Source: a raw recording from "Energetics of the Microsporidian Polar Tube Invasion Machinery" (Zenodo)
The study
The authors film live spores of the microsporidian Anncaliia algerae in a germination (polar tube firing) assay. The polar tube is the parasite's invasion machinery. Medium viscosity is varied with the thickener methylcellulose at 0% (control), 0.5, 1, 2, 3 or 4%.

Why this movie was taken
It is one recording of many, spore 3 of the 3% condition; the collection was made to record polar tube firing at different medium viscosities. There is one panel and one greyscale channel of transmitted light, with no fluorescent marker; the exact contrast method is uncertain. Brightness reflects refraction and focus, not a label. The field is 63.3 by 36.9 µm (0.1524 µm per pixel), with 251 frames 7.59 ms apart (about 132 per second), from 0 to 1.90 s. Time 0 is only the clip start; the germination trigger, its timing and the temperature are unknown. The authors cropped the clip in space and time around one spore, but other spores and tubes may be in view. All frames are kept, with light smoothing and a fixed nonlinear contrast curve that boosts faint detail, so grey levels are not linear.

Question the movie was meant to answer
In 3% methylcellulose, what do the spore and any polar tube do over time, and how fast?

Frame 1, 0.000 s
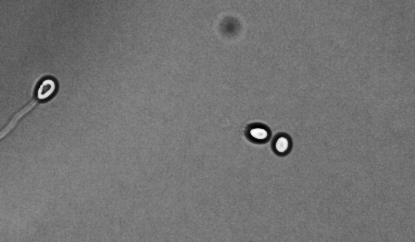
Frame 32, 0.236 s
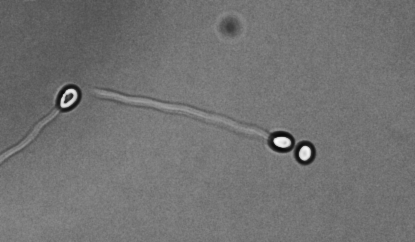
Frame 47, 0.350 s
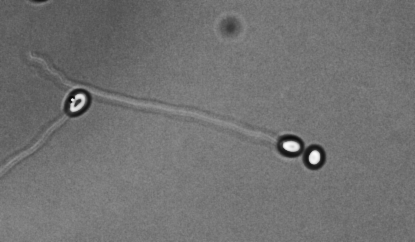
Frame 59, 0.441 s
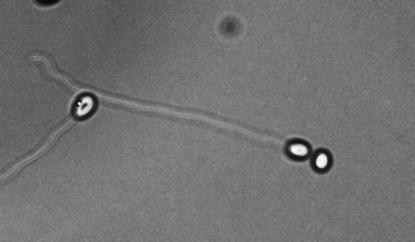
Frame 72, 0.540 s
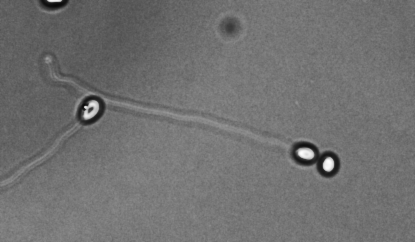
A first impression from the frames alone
The tube's early extension looks near-exponential: speed rises with the length already out, then becomes constant. Seen: the noted lengths (about 1.5, 3.5, 8, 17 and 27-28 µm at 0.076, 0.122, 0.160, 0.198 and 0.236 s) roughly double every 35 ms up to about 17 µm, then grow linearly near 300 µm/s until the stall. Inference: a pressure step against fixed resistance should not make speed scale with emerged length. Positive feedback could, for example internal resistance falling as coils leave, an apex that opens progressively, or pressure rising during firing. The notes call this only a slow start followed by acceleration. There are few points, and short early tubes are partly hidden by the spore's dark rim.

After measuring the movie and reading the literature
Parasite tube accelerates; exponential form not general
The parasite's firing tube speeds up as it comes out in all five spores traced, but in this spore and one other it first creeps about one micrometre and then launches abruptly, so a smooth exponential start is not a general rule.

When this microsporidian fires, a hollow polar tube leaves one end of the spore in a fraction of a second. The first reader saw speed grow with the length already out, called it near-exponential, and suggested a feedback. The missing test comes first: nothing in these films measures pressure, the opening at the apex or depth, so any mechanism is untested. Only five spores could be traced.

The acceleration is real in 5 of 5. I traced the tip in every frame in the moving frame of the spore, since the field drifts about 17 µm/s, and the reader's lengths from 0.160 s on hold within about 1 µm.

A smooth exponential does not describe this spore. About 1 µm creeps out at 12-15 µm/s and almost pauses between frames 11 and 14. Speed then breaks to about 120 µm/s near frame 15, dips near 80 and climbs past 300. A free hidden length does not rescue the exponential (-15 against about -50), and none of 400 simulated exponentials imitated the break. Nor is there a plateau near 300: speed rises until the tip passes a neighbouring spore, then drops to about 100. Whether the neighbour causes that is untested.

The 0% spore shows the same creep and launch, from 19 to 114 µm/s. In both, the creeping stub already looks like the settled tube base and a second tip measure agrees, which argues against focus or a faint tip. A sudden turn into the image plane could still contribute, because lengths are projections.

Three spores do not support a general staged launch. The 0.5% spore favours the exponential in its early window, 3% spore 1 has little creep, and the 1% jump coincides with a bend. Even in the main spore, exponential growth after the launch fits as well as constant acceleration or better up to 16 µm. So smooth exponential is clearly rejected in 2 of 5 spores, not in all, and the windows were chosen after seeing the data.

The source paper already fits length-time curves in all six media with a logistic, which begins exponentially, and an earlier paper on this species used another sigmoid and reported accelerations of similar size. The overall shape is therefore already in print. Left over is a possible two-step launch in 2 of 5 spores, for which I found no description in the passages read. Tracing the rest of the deposited spores would show whether it is common.

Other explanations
1. Smooth positive feedback, speed proportional to emerged length. For: best of the compared models in 0.5%, tied in 1%. Against: main and 0%; over the full trace it loses in 4 of 5. About 10% in this spore; open in others.
2. Exponential growth starting only after a launch. For: best in main to 16 µm and in 3% spore 1 to 18 µm; tied with constant acceleration in 0% and 1%. Against: slightly worse than constant acceleration over full main (-47 vs -51) and full 0.5% (-73 vs -77). Not excluded, about 30%.
3. Roughly constant acceleration after onset. For: main power-law exponent 2.05, launch-phase acceleration about 1,940 µm/s², within the published maximum of 1,503 ± 1,082. Against: exponents run from 1.4 to 5 among spores. About 35% as the description after launch.
4. The authors' logistic. Gives the broad shape; misses the creep and launch by 0.5 to -0.8 µm in main and up to 1.2 µm in 0%. A summary, not a mechanism.
5. Artefact (rim, tilt, drift, path). Drift corrected; stub contrast and second tip measure argue against defocus or faintness in main and 0%. An unchanging tilt would only rescale speed; a sudden turn into the image plane could add to the break. About 10-15% for main and 0%; likely contributes in 1%.
6. External drag. Creep and launch speeds are similar at 0% and 3%, but with one such spore each; untested.

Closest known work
Nearest: PMC10942582 (opened, passages). Same dataset and length-time curves, sigmoid fits. Left as new: only the sub-stage of about 1 µm creep and abrupt launch, in 2 of 5 spores.
PMC7526891 (opened, passages): A. algerae, 20 length-time curves, four-parameter sigmoid fit, maximum speed 235 ± 61 µm/s and acceleration 1,503 ± 1,082 µm/s²; elongation treated as one phase. No creep stage found in the passages read; its S5 Fig could show one and could not be viewed.
PMC10931468 (opened, passages): Vairimorpha necatrix, 53 events, mean maximum 281 µm/s, 15 frames/s.
PMC9205923 (opened, passages): staged nematocyst discharge; an analogy in another organism.
PMC10381864: opened by keyword search, no match. Frixione et al. 1992, cited by the source for speeds, was not available to me and may describe early extrusion.

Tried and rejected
- Smooth exponential with free hidden length, full trace: worse than the best rival in 4 of 5 spores, tied in 1%. Early window: not rejected in 1%, only marginally worse in 3% spore 1 (-61 vs -65), preferred in 0.5%. My earlier wording leaned too much on the full traces.
- The 1% spore as a third example of the launch: withdrawn. Before the bend the hinge is only 17 to 46 µm/s, though it still beats the exponential (-86 vs -75).
- Constant speed after 17 µm: rejected for main.
- Slow then strictly linear, full main trace: rejected (-7), so the reader's 'switch to constant speed' refuter is only half met.
- Drift and threshold as causes of the creep: rejected.
- Late 0% trace and parts of the 1% trace have contrast gaps; the 0% fits stop at frame 26.
- Not run: the remaining spores of the collection, including 2% and 4%, because five extra movies was the limit; any test of pressure, apex opening or depth, which this recording cannot give.

